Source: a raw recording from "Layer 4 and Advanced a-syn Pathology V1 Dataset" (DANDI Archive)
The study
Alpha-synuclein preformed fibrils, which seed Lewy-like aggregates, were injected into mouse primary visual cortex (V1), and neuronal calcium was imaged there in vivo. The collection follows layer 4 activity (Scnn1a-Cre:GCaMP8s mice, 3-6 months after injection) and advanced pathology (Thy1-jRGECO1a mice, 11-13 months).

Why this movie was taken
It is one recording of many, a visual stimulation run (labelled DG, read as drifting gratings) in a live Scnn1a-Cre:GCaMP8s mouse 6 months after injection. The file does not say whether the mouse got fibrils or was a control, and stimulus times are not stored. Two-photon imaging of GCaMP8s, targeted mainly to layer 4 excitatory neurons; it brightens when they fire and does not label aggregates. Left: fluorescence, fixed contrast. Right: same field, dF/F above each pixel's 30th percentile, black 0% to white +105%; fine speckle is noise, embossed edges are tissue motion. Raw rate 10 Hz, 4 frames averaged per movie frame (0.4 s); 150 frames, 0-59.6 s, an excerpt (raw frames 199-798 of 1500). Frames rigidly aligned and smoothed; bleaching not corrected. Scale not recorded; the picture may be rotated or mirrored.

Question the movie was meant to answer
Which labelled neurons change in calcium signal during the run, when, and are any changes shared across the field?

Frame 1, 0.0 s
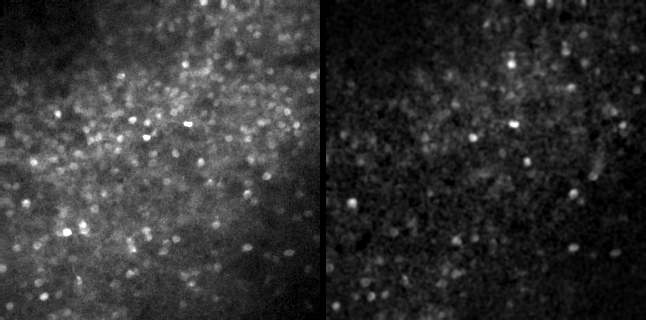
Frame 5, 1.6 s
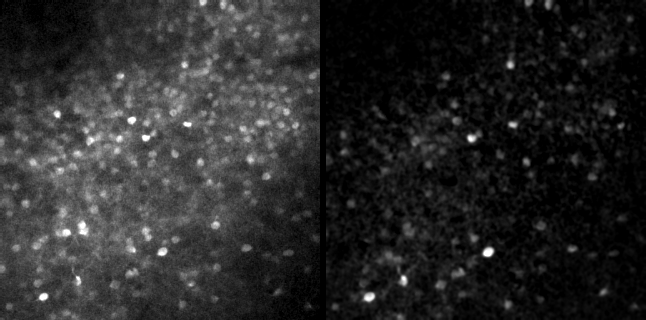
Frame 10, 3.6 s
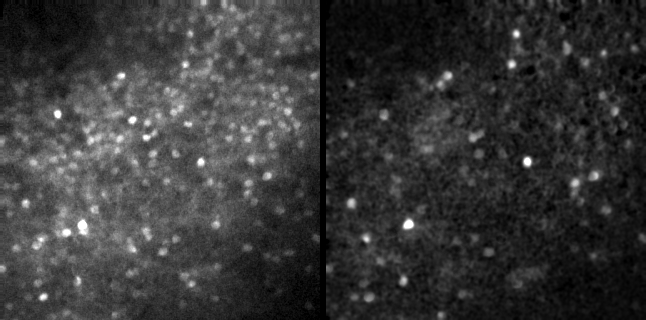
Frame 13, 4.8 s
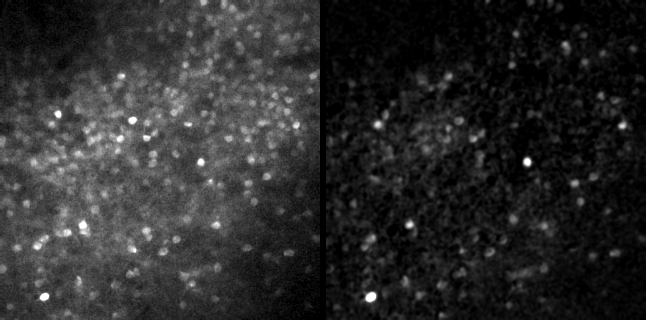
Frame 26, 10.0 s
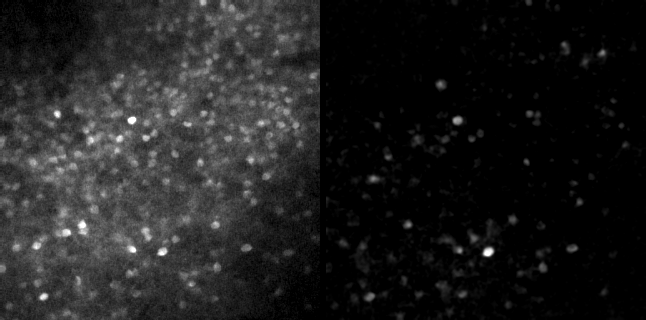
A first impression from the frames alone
The active population may repeat after about 32 s, eight of the 4 s cycles. The notes describe the 4 s rhythm but no longer order. In the contact sheets, frames about 32 s apart share several active somata. At 0.0 and 32.0 s the neuron right of centre and two right-side cells (one mid-field, one lower) are active. At 3.6 and 35.6 s the right-of-centre cell, a right-side cell, a left-edge cell and, weakly at first, a central cell recur. At 15.2 and 47.6 s a left-band cell, a central upper-band pair, a lower-left cell and the lower-centre cluster recur. The lower-centre neuron bursts at 20.8 and 52.8 s, and the near-top neuron is visible around 20.4 and again from 52.4 s. Inference: eight stimulus conditions of 4 s shown in a fixed order would bring the same tuned cells back every 32 s. The match is only partial (10.0/42.4, 13.6/45.6 and 24.8/56.8 s look different), and this excerpt holds fewer than two periods.

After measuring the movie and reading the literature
Active neurons partly return after about 32 seconds
In one minute of imaging mouse visual cortex, 51 of 212 active cells matched their own earlier activity best after 32 seconds, but slow drift alone gives nearly that many often enough, and none of five other recordings showed a significant 32-second return.

The deciding tests, similarity at 64 and 96 s in the full 1500 frames and comparison with the stimulus log, cannot be run here. The test that could be run, a null keeping the slow correlations, is not significant once the choice of lag is counted (p = 0.18-0.49), and none of five other grating movies, two from the same mouse, peaks significantly at 32 s.

What is seen is turnover. In this movie 112 of 212 active neurons stay above half their peak for one 4 s cycle, 71 for two, 26 for three and 3 for four, after which others take over. Neighbouring cycles resemble each other in all six movies, as broadly tuned layer 4 cells could do for related gratings (PMC7092962), though the stimulus is not recorded.

The reader's recurrence is partly there. Overlap of active cells falls to 0.03 at 18 s, rises to 0.19 at 32 s and falls near zero at 46 s. Thirty-two seconds is the best lag for 51 of 212 cells (null mean 28, p = 0.066), and 41 of 212 exceed r = 0.4 there (null mean 15, p = 0.026). But two of the seven cycle pairs carry most of the match, and the upper half of the field does not peak at 32 s. The named examples are mixed: the right-of-centre cell (r = 0.94) and lower-centre cluster (0.77) return, the left-band cell does not, frames 1 and 81 share only three of twelve active cells, and the lower-centre neuron also peaks at six other times.

A fixed order of eight stimuli is therefore undecided. Strong synthetic fixed-order responses were found in 12 of 12 trials, weak ones in 4 of 12, so a weak order could be missed. Eight directions in 45 degree steps should also bring orientation cells back at 16 s, where similarity is low. I put chance or irregular recurrence at about 58% and the fixed order at 25%.

Processing matters in three ways. The excerpt holds less than two periods, so each 32 s comparison is made once. Centring and detrending within 60 s force negative similarity at middle lags and favour late humps. Four-frame averaging cannot by itself make a 32 s return, and rigid alignment or focus is an unlikely source (image-quality autocorrelation 0.07 at 32 s), though raw displacement was not available.

If true, the fixed order would read out the protocol. The nearest paper opened, PMC9981605, already shows ordered gratings stepping tuned V1 cells through a sequence; nothing established is new here. Treatment is unknown, so nothing bears on synuclein.

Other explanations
1) Fixed order of eight 4 s stimuli (about 25%). For: peak at exactly 8 cycles. Against: 0 of 5 other DG runs; eight directions in 45 degree steps should bring non-direction-selective orientation cells back at 16 s, where similarity is low, though finer ordered orientation steps would not. Power, with the null refitted to each synthetic set: responses of 2 SD were found in 12 of 12, but of 1 SD in only 4 of 12 (1 of 12 lag-corrected); an earlier version, with narrower tuning, found 1 SD in 30%. So a strong fixed-order drive should have shown; a weak one is not excluded.
2) A longer list, or random order with occasional repeats (about 12%). Fits the scattered best lags; untestable without the log.
3) Artefact of focus, motion, detrending, averaging or saturation (about 5%). Residual shifts at most 0.5 px, 0.1% of pixels saturated, peak present without detrending. Out-of-plane motion is controlled only through image correlation.
4) Travelling retinotopic stimulus: little support. Phase gradient 0.18 and 0.17 against null 95% of 0.21 and 0.21; slight local clustering (0.089 under 12 px).
5) Synuclein pathology: not testable.

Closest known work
Nearest: PMC9981605 (opened in passages): mouse V1 two-photon imaging with random versus rotating gratings. Same: an ordered grating series steps tuned V1 cells through a sequence, with modulation reflecting the preceding orientation. Differs: 4 Hz, 30 degree steps, GCaMP6f, known order, no synuclein model. Left as new here: nothing established; only an unproven 32 s recurrence in one excerpt.
PMC7092962 (opened in passages): 16 (once 8) directions; about 90% of layer 4 neurons respond, bandwidth about 43 degrees. Supports sharing of cells between neighbouring orientations; 6.5 s stimulus, 13 s blank, no recurrence analysis seen.
PMC8643497 (opened in passages): cortical dysfunction after striatal synuclein seeding; whisking related, no gratings in the passages read.
PMC11785254 (opened in passages): synuclein seeding and cortical hyperexcitability; no visual sequence in the passages read.
PMC6971207 (opening of the abstract only): layer 4 calcium imaging in mouse V1 with repeated phase-reversing gratings over days.

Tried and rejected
Independent circular shifts: not a fair null, since each cell keeps its own periodicity and the null itself rises at 28-32 s. Quadratic detrending: favours long-lag humps; repeated without detrending and with several high-pass widths. Cycle permutation: too liberal; replaced with the AR null, which in turn absorbs some true signal, so power was checked. First AR run stopped after two movies by an indexing error; redone. Peak-time test: among 103 cells with peaks in both parts, the shift from a 32 s repeat was broad, 34 of 103 within 4 s. Three repeats per condition: no regular 12 s boundary. My first lower-centre coordinates hit a neighbour; corrected in a check. Could not be run: similarity at 64 and 96 s in all 1500 raw frames, comparison with the stimulus log, and matching for raw displacement before alignment.

